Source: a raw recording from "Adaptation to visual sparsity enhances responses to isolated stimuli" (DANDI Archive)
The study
The authors image genetically targeted neurons of the motion-vision pathways in the optic lobe of living, head-fixed female flies shown light and dark patterns, and ask how these neurons adapt to stimulus sparsity, i.e. whether contrast changes are rare and isolated or dense.

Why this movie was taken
It is one of many recordings, covering several cell types, made to compare responses to different stimuli; it was not chosen for what it shows and may be uneventful. Mi1 neurons (ON-pathway medulla cells; R19F01 driver) express GCaMP6f, brighter with more calcium. One two-photon plane, 930 nm excitation. Top panel: fluorescence. Bottom: change from each pixel's median in the clip (grey none, white brighter, black dimmer). First minute of a 6 min recording, 0 to 59.69 s, 195 frames, each averaging 4 raw frames (about 0.31 s) at the stated 13 frames/s; the file also carries a conflicting rate of 3. Background subtracted and smoothed; fixed contrast. Large alignment jumps were undone in 31 raw frames; remaining whole-image jumps are not neural activity, and paired black and white edges may be tissue motion. Bleaching uncorrected. Stimuli and their times are not recorded; no scale; orientation may be rotated or mirrored.

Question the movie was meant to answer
Does calcium in Mi1 neurons change during visual stimulation, and if so when, where and in which direction?

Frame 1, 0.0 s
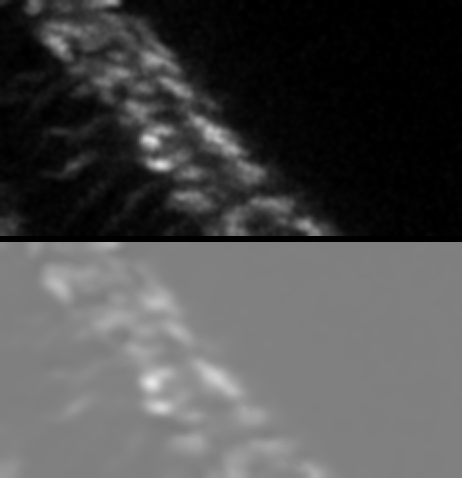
The Mi1 neurons here start with calcium above their typical level for this minute: nearly every arbor is brighter than its own median, without the paired dark edges tissue motion would leave. The strongest excess is in a few compact varicosities and a stretch along the opposite margin of the neuropil, so the elevation is uneven across arbors. A response to light already under way could explain this, but so could GCaMP6f that has not yet bleached; one frame cannot separate them.

Mi1 is known to occur once per medulla column, so neighbouring cells sample neighbouring points in visual space. Its arbors concentrate in layers M1, M5 and M9–10, and the clustered processes in this oblique strip are probably one or more of these layers, with the thin fibres being neurites running between layers or toward cell bodies. From other work, light hyperpolarises L1, reducing its glutamatergic inhibition, though Mi1 keeps its ON response when it alone lacks the glutamate-gated channel, so parallel routes, including GABAergic ones, also carry it [PMC6845231]. Mi1 depolarises, calcium enters, and it probably releases acetylcholine onto T4 direction-selective dendrites [PMC5435463].

The experiment asks how such signals depend on whether contrast changes are rare or dense. Synchronous changes would suggest widespread drive, and changes travelling or confined to certain columns local drive, though stimulus times are unknown.

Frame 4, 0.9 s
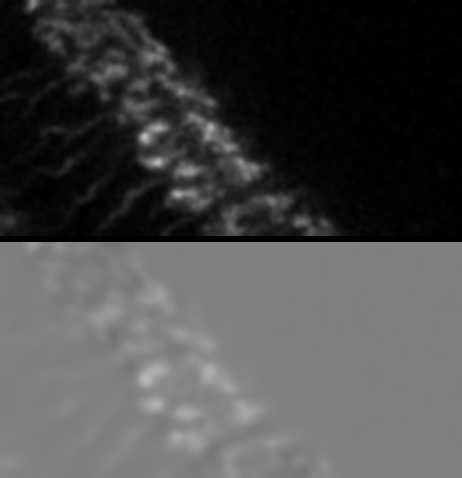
Mi1 calcium peaks and then falls across most of the arbors, as expected if a shared depolarisation is ending and calcium is being pumped out. Nearly all arbors are brighter still at 0.3 s, by roughly a fifth overall, then dim together in two steps by 0.9 s. Those at the upper end of the strip and in the ring-like group near its lower end come close to their minute-long median, while the two brightest varicosities fall but stay elevated at nearly twice theirs.

The decline is uneven: two neighbouring clusters just below those varicosities keep most of their signal. Bleaching should dim all arbors by a similar fraction and cannot produce the initial rise, so it is not the main cause, though a small shift in focus could also be uneven. A fall within about 0.6 s fits GCaMP6f decay. Light dimming, which would restore inhibition of Mi1, is one possible cause, but a transient response fading under steady light would look similar.

The first frame was probably smeared by motion, so the thin neurites appearing sharper since then need not mean they gained calcium.

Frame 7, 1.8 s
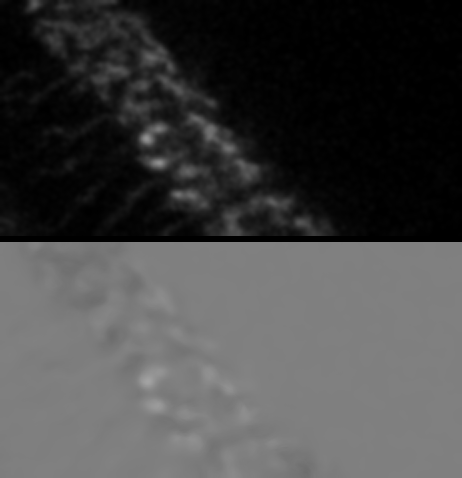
Calcium keeps falling across the Mi1 arbors, more gradually than before, and some now drop below their usual level. By 1.8 s the arbors at the upper end of the strip are dimmer than their median for the minute. Bleaching alone cannot explain this, because steady fading would leave these early frames above the median. Most likely the earlier depolarisation has ended and calcium is being cleared, perhaps with L1's glutamatergic inhibition pushing Mi1 lower, though a slight focus change could contribute.

The two clusters that held their signal at 0.9 s now lose most of their excess, so they were delayed rather than spared. The two brightest varicosities also decline but remain clearly elevated. This staggering could mean that columns lose their drive at different times, or that arbors started from different calcium loads and clear them at different rates. The thin neurites fade steadily over the same interval, to about half their 0.9 s level, so the dimming is not confined to the arbors.

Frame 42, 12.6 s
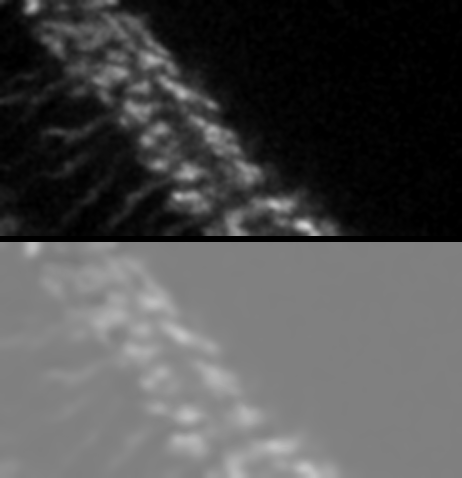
The whole Mi1 array fires in a regular rhythm. After staying low until about 4.0 s, calcium rises and falls along the entire strip five times, peaking at about 4.3, 6.5, 8.6, 10.5 and 12.6 s, so these columns share a repeated drive. In the last cycle the arbors are high at 10.8 s, partly down at 11.1 s and near or below their median from 11.4 to 12.0 s, then rise together by 12.3 s. Tissue motion blurs 11.4 and 11.7 s, but at 12.0 s the same arbors are sharp and dim, so the trough is a real calcium drop. The thin neurites follow.

The photon speckle in the tissue-free area roughly doubles during each pulse and subsides between them. This is probably stray stimulus light, which makes a flashing bright field the likeliest cause: light relieves inhibition of Mi1, and calcium clears when it goes.

The pulses are not identical everywhere: at 11.1 s an upper cluster and the ring-like group keep the most excess, and the two varicosities dominant at 1.8 s no longer stand out. Most arbors now exceed their 1.8 s level, ruling out bleaching as the main cause of the early dimming.

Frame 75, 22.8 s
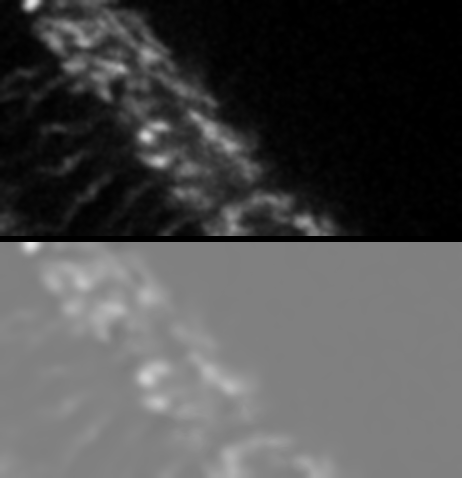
The Mi1 array passes from shared pulses to a sustained, uneven elevation. Two more whole-strip pulses peak at about 14.8 and 16.9 s, and then the rhythm stops. Calcium next rises at the upper end from 18.2 s, reaching about three times its median by 18.8 s. The middle columns follow by about 19.1 s and the lower inner clusters by 19.7 to 20.3 s, while most of the ring-like group stays below its median until about 21 to 22 s. Neurites brighten strongly by 20 s. Unlike the pulses, this rise does not come with a surge of speckle outside the tissue, so a bright full-field flash is unlikely; slowly changing or local contrast, or recovery after the flashes, could produce it.

Local differences persist on this plateau. From 20.9 to 22.8 s the upper end stays elevated, the rounded cluster midway along the inner margin (the two varicosities that led at the start) gains, and the ring climbs above its median. The two inner clusters just below the rounded one change little, but the outer patch across from them falls, so inner and outer arbors do not always match. The outer stretch across from the rounded cluster gains slightly with it. A small focus shift could contribute.

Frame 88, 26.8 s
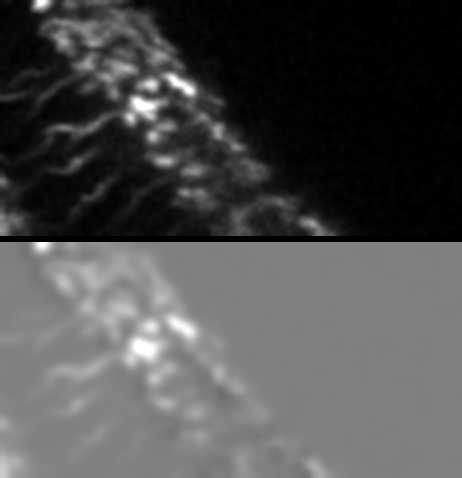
A small group of neighbouring Mi1 columns now takes up calcium abruptly, the strongest local response so far. The array first quiets: the clusters that led at 22.8 s fade by 24.9 s, and most arbors sit near their median from 25.5 to 26.2 s. At 26.5 s the inner-margin arbors just above the rounded cluster rise, together with the outer stretch across from them, and both are far brighter at 26.8 s. The neurite entering that inner cluster rises in step, so these parts probably belong to the same cell or adjacent columns, strengthening the two-layer reading at 22.8 s.

Arbors at the upper end follow more weakly by 26.8 s, while the lower ring-like group stays low. The tissue shifts between frames, but displacement would not make one patch this much brighter. A local brightening that relieves L1 inhibition is the likely cause, its spread over about 0.6 s including GCaMP6f's rise time.

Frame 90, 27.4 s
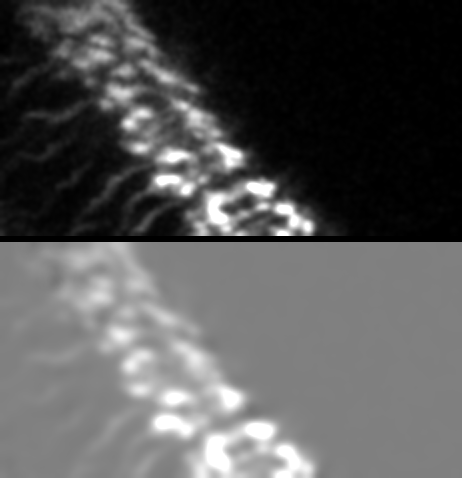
Calcium activity moves through the Mi1 array, so the patch that lit up at 26.8 s was the start of a sequence rather than an isolated local response. At 27.1 s the clusters just below it brighten along both margins, and the upper-end arbors rise too. By 27.4 s the starting patch and upper end are fading, while the lowest inner clusters and the ring-like group, dim at 26.8 s, become the brightest. The whole tissue has shifted by 27.4 s, exaggerating differences from the median, but recognisable arbors differ strongly in fluorescence itself.

Inner and outer arbors rise at roughly matching levels, and the lower neurites brighten as the upper ones dim, again suggesting that whole columns respond together. Because Mi1 columns map visual space, a bright edge crossing the visual field could relieve L1 inhibition column by column. The early rise at the upper end does not fit one simple one-way sweep, so separate local brightenings in quick succession remain possible.

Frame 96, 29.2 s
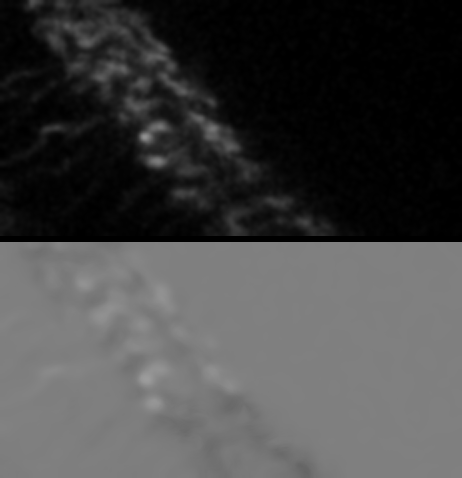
Calcium now drains from the whole Mi1 array, ending the wave of activity seen at 27.4 s. The fall is steepest between 27.4 and 28.0 s and then slows. The ring-like group, among the last to light up, still leads at 28.0 s, yet by 28.9 s it and the clusters just above it are among the dimmest arbors. This looks like a brief drive ending, with calcium then being pumped out and GCaMP6f releasing it. The lower neurites fade too.

Motion smears the array at 28.6 s as the tissue returns to the position it held before 27.4 s, so dark patches in the change signal partly reflect position, but the low fluorescence of the ring is real. It was also low at 26.8 s, so this may be a return to baseline rather than active suppression by L1.

The rounded cluster and the outer stretch across from it hold roughly steady from 28.3 to 29.2 s, apart from the smeared frame. These columns probably retain some local drive, although a focus change could contribute.

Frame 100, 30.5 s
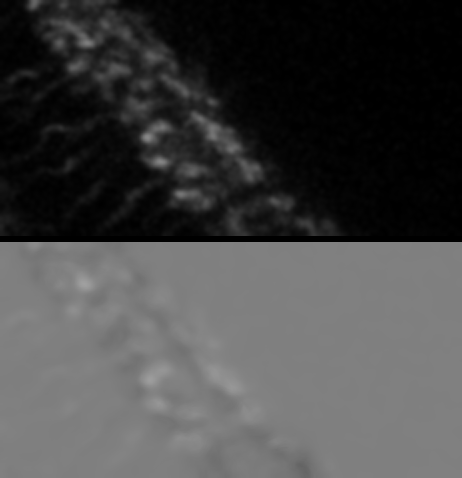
Calcium returns to the lower-middle Mi1 columns, about a second after they emptied. The two inner clusters just below the rounded cluster are still dim at 29.5 s, gain a little by 29.8 to 30.2 s, and are clearly brighter at 30.5 s, about twice their 29.5 s level. The outer patch across from them rises on the same schedule, and so do the neurites running toward these clusters, including one that was barely visible at 29.2 s. This again fits whole columns responding together, if the two margins hold arbors of the same cells. The likely cause is renewed local relief from L1 inhibition, though a small focus change could also sharpen the fine neurites.

The drive is not global: the rounded cluster stays roughly steady, and arbors farther up the strip change little. The ring-like group recovers only slightly and stays partly below its median. The rise is modest and slower than the 26.8 s burst, suggesting weaker or more gradual input.

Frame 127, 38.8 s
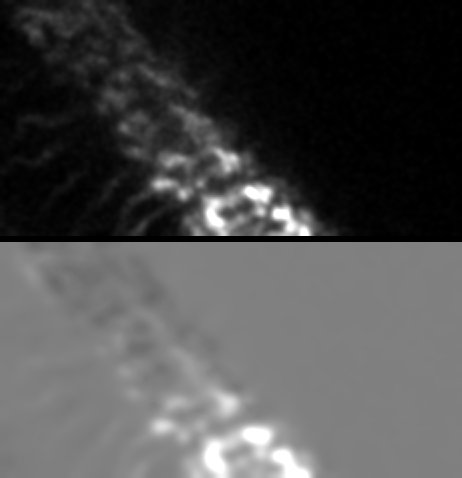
Calcium surges in the Mi1 columns at the lower end of the strip, and this time the activity starts there and spreads up the array, opposite to the mainly downward order at 26.8 to 27.4 s. Since 30.5 s the array had been mostly quiet. Only the patch at the outer margin beyond the ring-like group rose well above its median, around 32 to 33 s, before subsiding by about 35.7 s. This patch is back near its median at 36.9 s, climbs from 37.2 to 37.8 s, and more than doubles its median level by 38.5 s. By 38.8 s the whole ring is intensely bright, and the lowest inner clusters and the outer patch across from them have risen less. The lowest neurites brighten too.

Motion smears the 38.5 s frame, but it would not raise the ring's fluorescence this much. The upper arbors stay low and are slightly dimmer, so the drive is local. A bright edge or patch reaching these columns could release them from inhibition in turn; speckle outside the tissue rises slightly from 37.5 to 38.5 s, which could be stray light from such a stimulus. The ring's near-baseline level at 30.5 s therefore reflected weak drive, not lost responsiveness.

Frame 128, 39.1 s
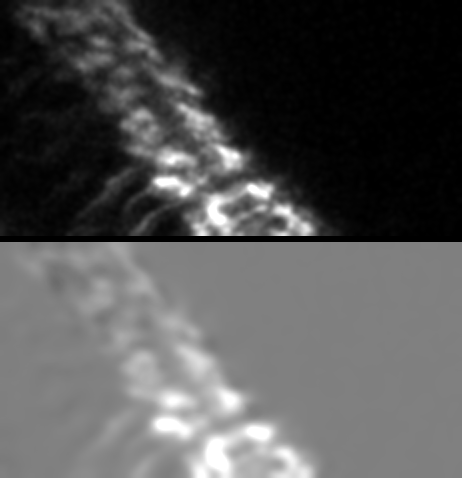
Calcium now rises up the Mi1 array, so the surge at 38.8 s was the leading end of a wider response, not drive confined to the lowest columns. Within about 0.3 s, the lowest inner clusters and the outer stretch across from them become nearly as bright as the ring. The rounded cluster and its outer counterpart gain less, and the upper arbors move from slightly below their median to modestly above it. Meanwhile the ring's outermost patches are already fading, while its inner side stays intense.

Inner and outer arbors again rise together, and the neurites entering the lower clusters brighten with them, supporting whole-column responses. A bright edge releasing columns from L1 inhibition in turn would explain this order. However, the upper arbors rise almost together, so a weaker, widespread brightening could be added to the local one. They are also sharper than at 38.8 s, so reduced motion or a focus change may account for part of their smaller gain.

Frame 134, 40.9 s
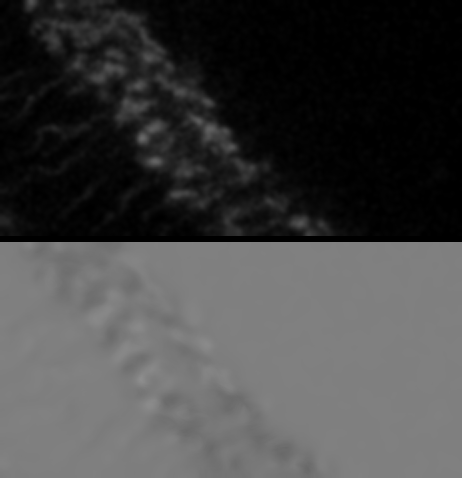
Calcium activity completes its passage up the Mi1 array, then drains almost everywhere within about a second. At 39.4 s the upper arbors catch up while the ring loses much of its excess, leaving the strip almost evenly elevated. By 39.7 s the lead has passed to the inner cluster just above the rounded one and the outer stretch across from it. The neurites beside this cluster also brighten, again fitting whole-column responses, though motion blurs 39.4 s and refocusing may sharpen these fibres.

A bright edge relieving L1 inhibition from the lower columns upward could produce this order. However, the upper end rises by 39.4 s and begins fading before that cluster does, so a broader brightening probably contributed.

The late-rising cluster still leads at 40.0 s, but most arbors approach their median by 40.3 s and change little afterward. The lower end settles slightly below its median, consistent with drive ending and calcium being cleared, without requiring active suppression.

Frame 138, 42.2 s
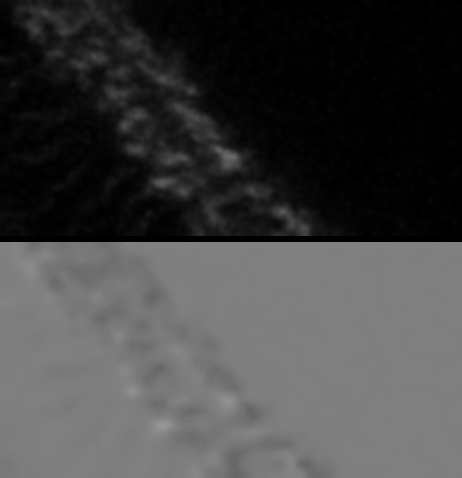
Mi1 calcium stays low across most of the array, with a small, local gain in the lower-middle columns. Between 40.9 and 41.2 s, the two inner clusters below the rounded one and the outer patch across from them brighten together, again along both margins. The tissue shifts in that same step, so a focus change could account for part of this gain, and the paired light and dark edges in the change signal are mostly displacement.

From 41.2 s the arbors hold nearly still, making later differences more trustworthy. The outer patch keeps its signal through 42.2 s, while the rounded cluster, the outer stretch across from it and the upper arbors slowly fade. The lower inner clusters also slip slightly, and the neurites are fainter by 42.2 s. Weak residual drive to a few columns, while calcium continues to clear from their neighbours, is the likeliest reading. Unlike the surge at 38.8 s, this gain does not spread, so nothing here suggests a new passing edge.

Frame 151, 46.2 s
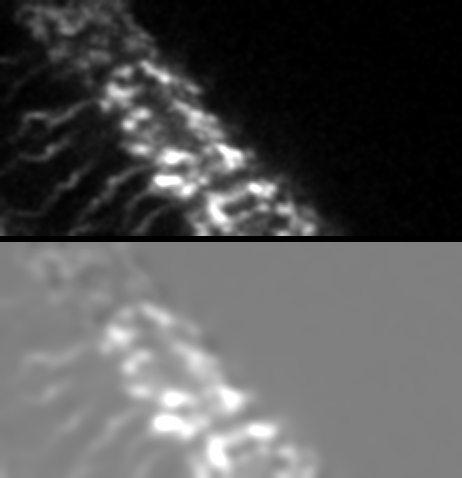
A wave of calcium climbs the Mi1 array again from its lower end, with a cleaner order than at 38.8 to 39.4 s. It follows a small, patchy gain, first at the upper end by 43.4 to 44.0 s and then in the lower inner clusters by 44.3 s. The patch beyond the ring-like group brightens at 45.2 s and the whole ring at 45.5 s. The lower inner clusters and the outer patch across from them follow at 45.8 s. By 46.2 s the rounded cluster, the one above it and the outer stretch opposite have joined, while the first patches are already fading. Motion smears 44.9 s, but the arbors are sharp before and during the wave.

The upper end stays only slightly above its median, so widespread brightening cannot explain this sequence. A bright edge relieving inhibition column by column is the likeliest cause, although lateral spread between columns cannot be excluded. Inner and outer arbors rise together and the neurites brighten in the same upward order, strengthening the whole-column reading. From other work, T4 does not simply compare neighbouring Mi1 cells: fast Mi1 and Tm3 input reaches the centre of its dendrite, and slower inputs such as Mi9 and Mi4 reach the two flanks [PMC7069908].

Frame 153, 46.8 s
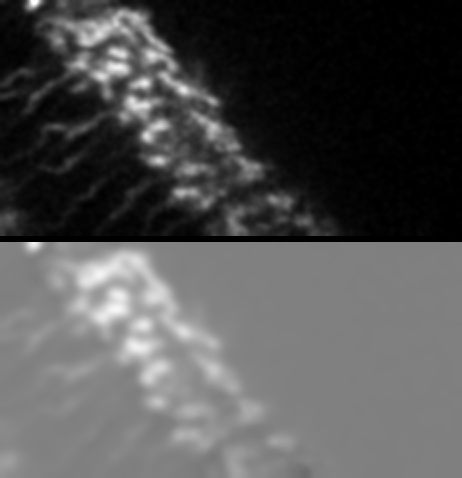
The calcium wave completes its climb of the Mi1 array, with the upper columns joining last and the lower ones emptying behind it. At 46.5 s, with the tissue nearly still, the rounded cluster and the one above it are at their strongest, along with the outer stretch across from them, while the ring-like group and lower inner clusters fall. The arbors just above them are already close to their peak, and only the upper end is just starting to rise. By 46.8 s the upper end is at its brightest, the middle is fading and the ring has lost most of its gain. The neurites follow: upper fibres brighten at 46.5 s as lower ones fade.

The whole climb takes about 1.6 s from the first patch at 45.2 s. Unlike at 39.4 s, the upper end does not rise early, so this is the clearest case for a bright edge relieving L1 inhibition column by column, each column responding only briefly. The tissue shifts at 46.8 s, bringing a bright spot into view at the upper edge, so that spot cannot be read as a calcium rise.

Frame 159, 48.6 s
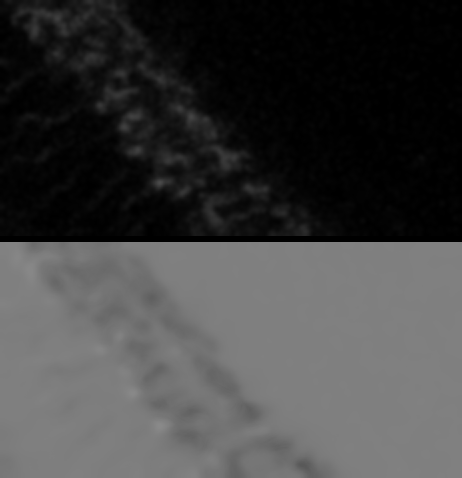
Calcium drains from the whole Mi1 array behind the completed wave, and the columns empty in the order they filled. At 47.1 s, with the tissue nearly still, every arbor is dimmer but the upper end still leads. By 47.4 s only that end remains slightly above its median, while the lower columns are already below theirs. The whole strip is below median by 48.0 s and changes little through 48.6 s, and the neurites nearly vanish with it.

The steep fall followed by a plateau fits drive ending, with calcium pumped out and GCaMP6f releasing it. Darkness behind a bright edge could also restore L1's inhibition and push Mi1 lower, but the trough need not be active suppression: a median raised by frequent activity would sit above true rest.

Motion blurs 47.4 and 47.7 s and leaves the array displaced, so the paired edges in the change signal are partly positional. The arbors are recognisable again by 48.0 s, however, and their fluorescence itself is low.

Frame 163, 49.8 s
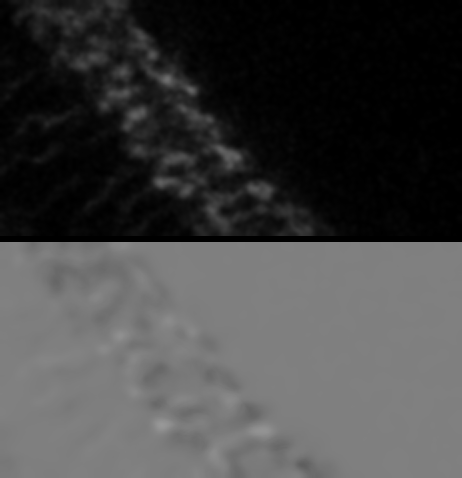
Calcium begins to return to the Mi1 array after about a second in the trough, and this time it rises modestly across many columns almost together. Recovery is barely under way at 49.2 s. By 49.5 s the lower inner clusters, the outer patches across from them, the outer stretch farther up and the ring-like group have all brightened, and the neurites become slightly clearer. The ring's outer side roughly doubles its trough level by 49.8 s, as much as any other part, but it does not lead and no ordered climb follows, so a weak, widespread relief from L1 inhibition fits better than another passing edge. The 49.2 s frame is slightly smeared, so sharper focus could explain part of this step, especially in the thin neurites.

By 49.8 s the upper outer stretch gains further, more than the inner arbors across from it, while the upper end changes little. Arbors on opposite margins may therefore not always rise equally, though a slight tilt or focus change could do this. The array remains displaced, so the remaining dark patches do not show that these arbors are still suppressed.

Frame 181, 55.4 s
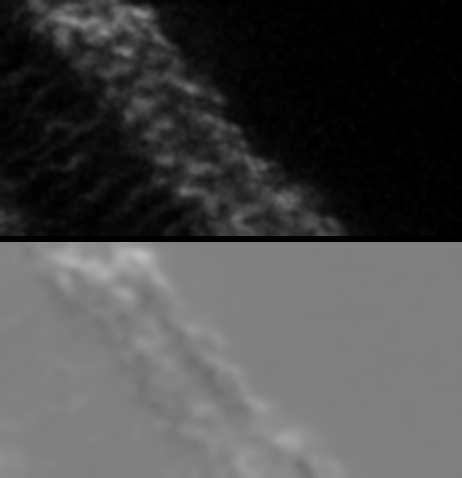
Calcium rises gradually across the Mi1 array, then becomes uneven, with no ordered climb like the one at 45.2 to 46.8 s. From about 50.5 to 52.6 s most columns recover slowly, the two lower inner clusters and the outer patch across from them leading, with the outer patch at almost one and a half times its median. The tissue then jumps, and from 53.5 to 54.2 s most arbors change little. Because it is moving again at 54.5 s, the brighter margins in that frame are partly displacement.

By 55.1 s, with the tissue back where it lay before the jump, much of the strip is above its median. The ring-like group has risen most, to about twice its median on its outer side; the cluster above the rounded one, its outer counterpart, the upper end and the neurites are brighter too. The rounded cluster and the arbors between the middle and upper end only return to about their median. These scattered gains fit weak, patchy relief from inhibition, strongest at the ring.

At 55.4 s the ring, lower clusters and outer patch dim while the upper end becomes brightest. Drive may be shifting toward the upper columns, but motion smears this frame, perhaps bringing different arbors into view. This step alone does not establish a new travelling wave.

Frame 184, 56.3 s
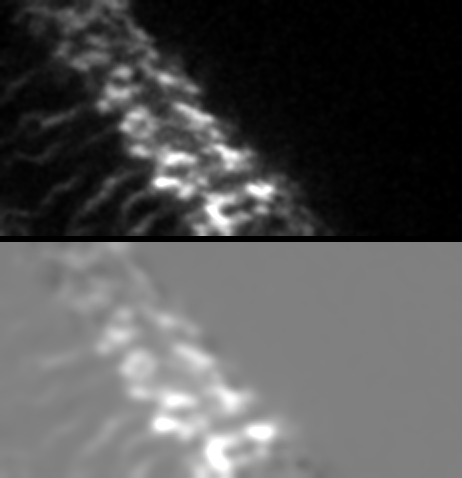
A wave of calcium now runs down the Mi1 array, the reverse of the climb at 45.2 to 46.8 s. The upper-end brightening at 55.4 s, which I left uncertain, now looks like its start. By 55.7 s the upper third is bright while the lower columns and ring-like group stay dim. At 56.0 s the rounded cluster, the one above it and the outer stretch opposite lead; by 56.3 s they are fading, and the lower inner clusters and ring are strongest. The patch beyond the ring has not yet risen.

The tissue shifts up to 56.0 s, but hardly afterward, when the ring brightens severalfold. Inner and outer arbors again rise together, and the neurites light in the same downward order.

The same columns firing in either order argues against a fixed delay gradient along the array. A bright edge moving the opposite way, releasing columns from L1 inhibition in turn, is the likeliest cause. Mi1 responds strongly in both directions, consistent with direction selectivity first arising downstream in T4.

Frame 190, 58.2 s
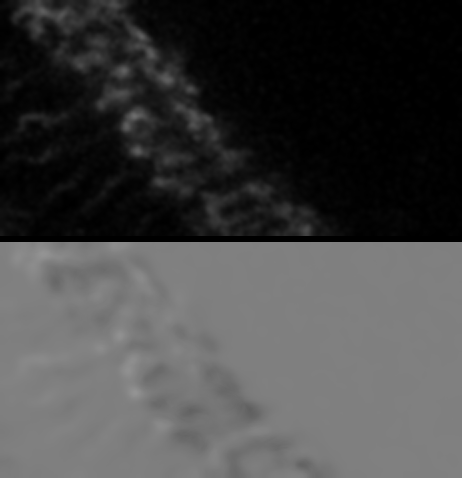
The calcium wave finishes its run down the Mi1 array and then drains in the order it arrived. At 56.6 s the patch beyond the ring-like group finally fires, while the ring is at or near its peak and the columns above are already fading. By 56.9 s that patch leads and the ring is falling. This patch rose first in the climb at 45.2 s and now rises last, so the reversal spans the whole visible array. That strengthens the case for a bright edge moving the opposite way and relieving L1 inhibition column by column.

The lowest columns stay elevated longest, still above their median at 57.2 s, but are dim by 57.8 to 58.2 s. The fall is steep, then flattens, as expected when drive ends and calcium is cleared; active suppression is not required. From 57.5 to 58.2 s the rounded cluster and upper arbors regain a little signal while the ring keeps fading. This may be weak renewed drive, although the displaced tissue or a focus change could also explain it.

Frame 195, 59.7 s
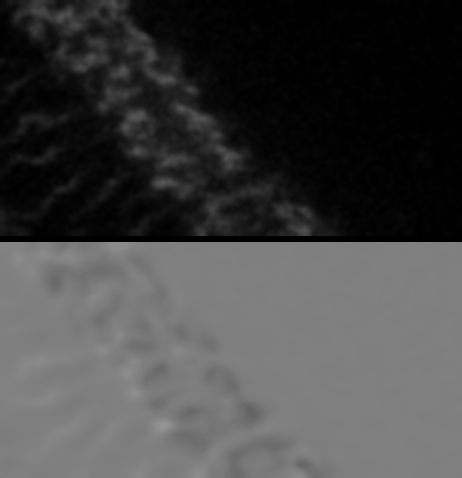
Calcium partly returns to the lower-middle Mi1 columns after the downward wave, without starting another. The two inner clusters below the rounded one and the outer patch across from them gain together from 58.5 to 58.8 s, hold through 59.4 s and slip slightly by 59.7 s, all still somewhat below their median. Neurites running toward them become clearer by 59.1 to 59.4 s. The rounded cluster fades slightly after 58.5 s, so the small recovery noted at 58.2 s does not build. The ring-like group stays low, with only a slight late gain.

The same columns were prominent in the recoveries at 30.5 and 41.2 s, whichever way the wave ran, whereas at 49.5 s the ring and upper outer stretch rose as much. They may receive residual drive or rest at higher calcium than their neighbours, though lying better in focus could mimic this. The array stays displaced, with small focus changes, so its dark patches do not establish suppression.

Over this minute Mi1 calcium pulses in rhythm, holds an uneven plateau and then crosses the array in ordered waves. Speckle outside the tissue ties the early pulses to probable stimulus light; for the waves, without stimulus times, the link remains inference.

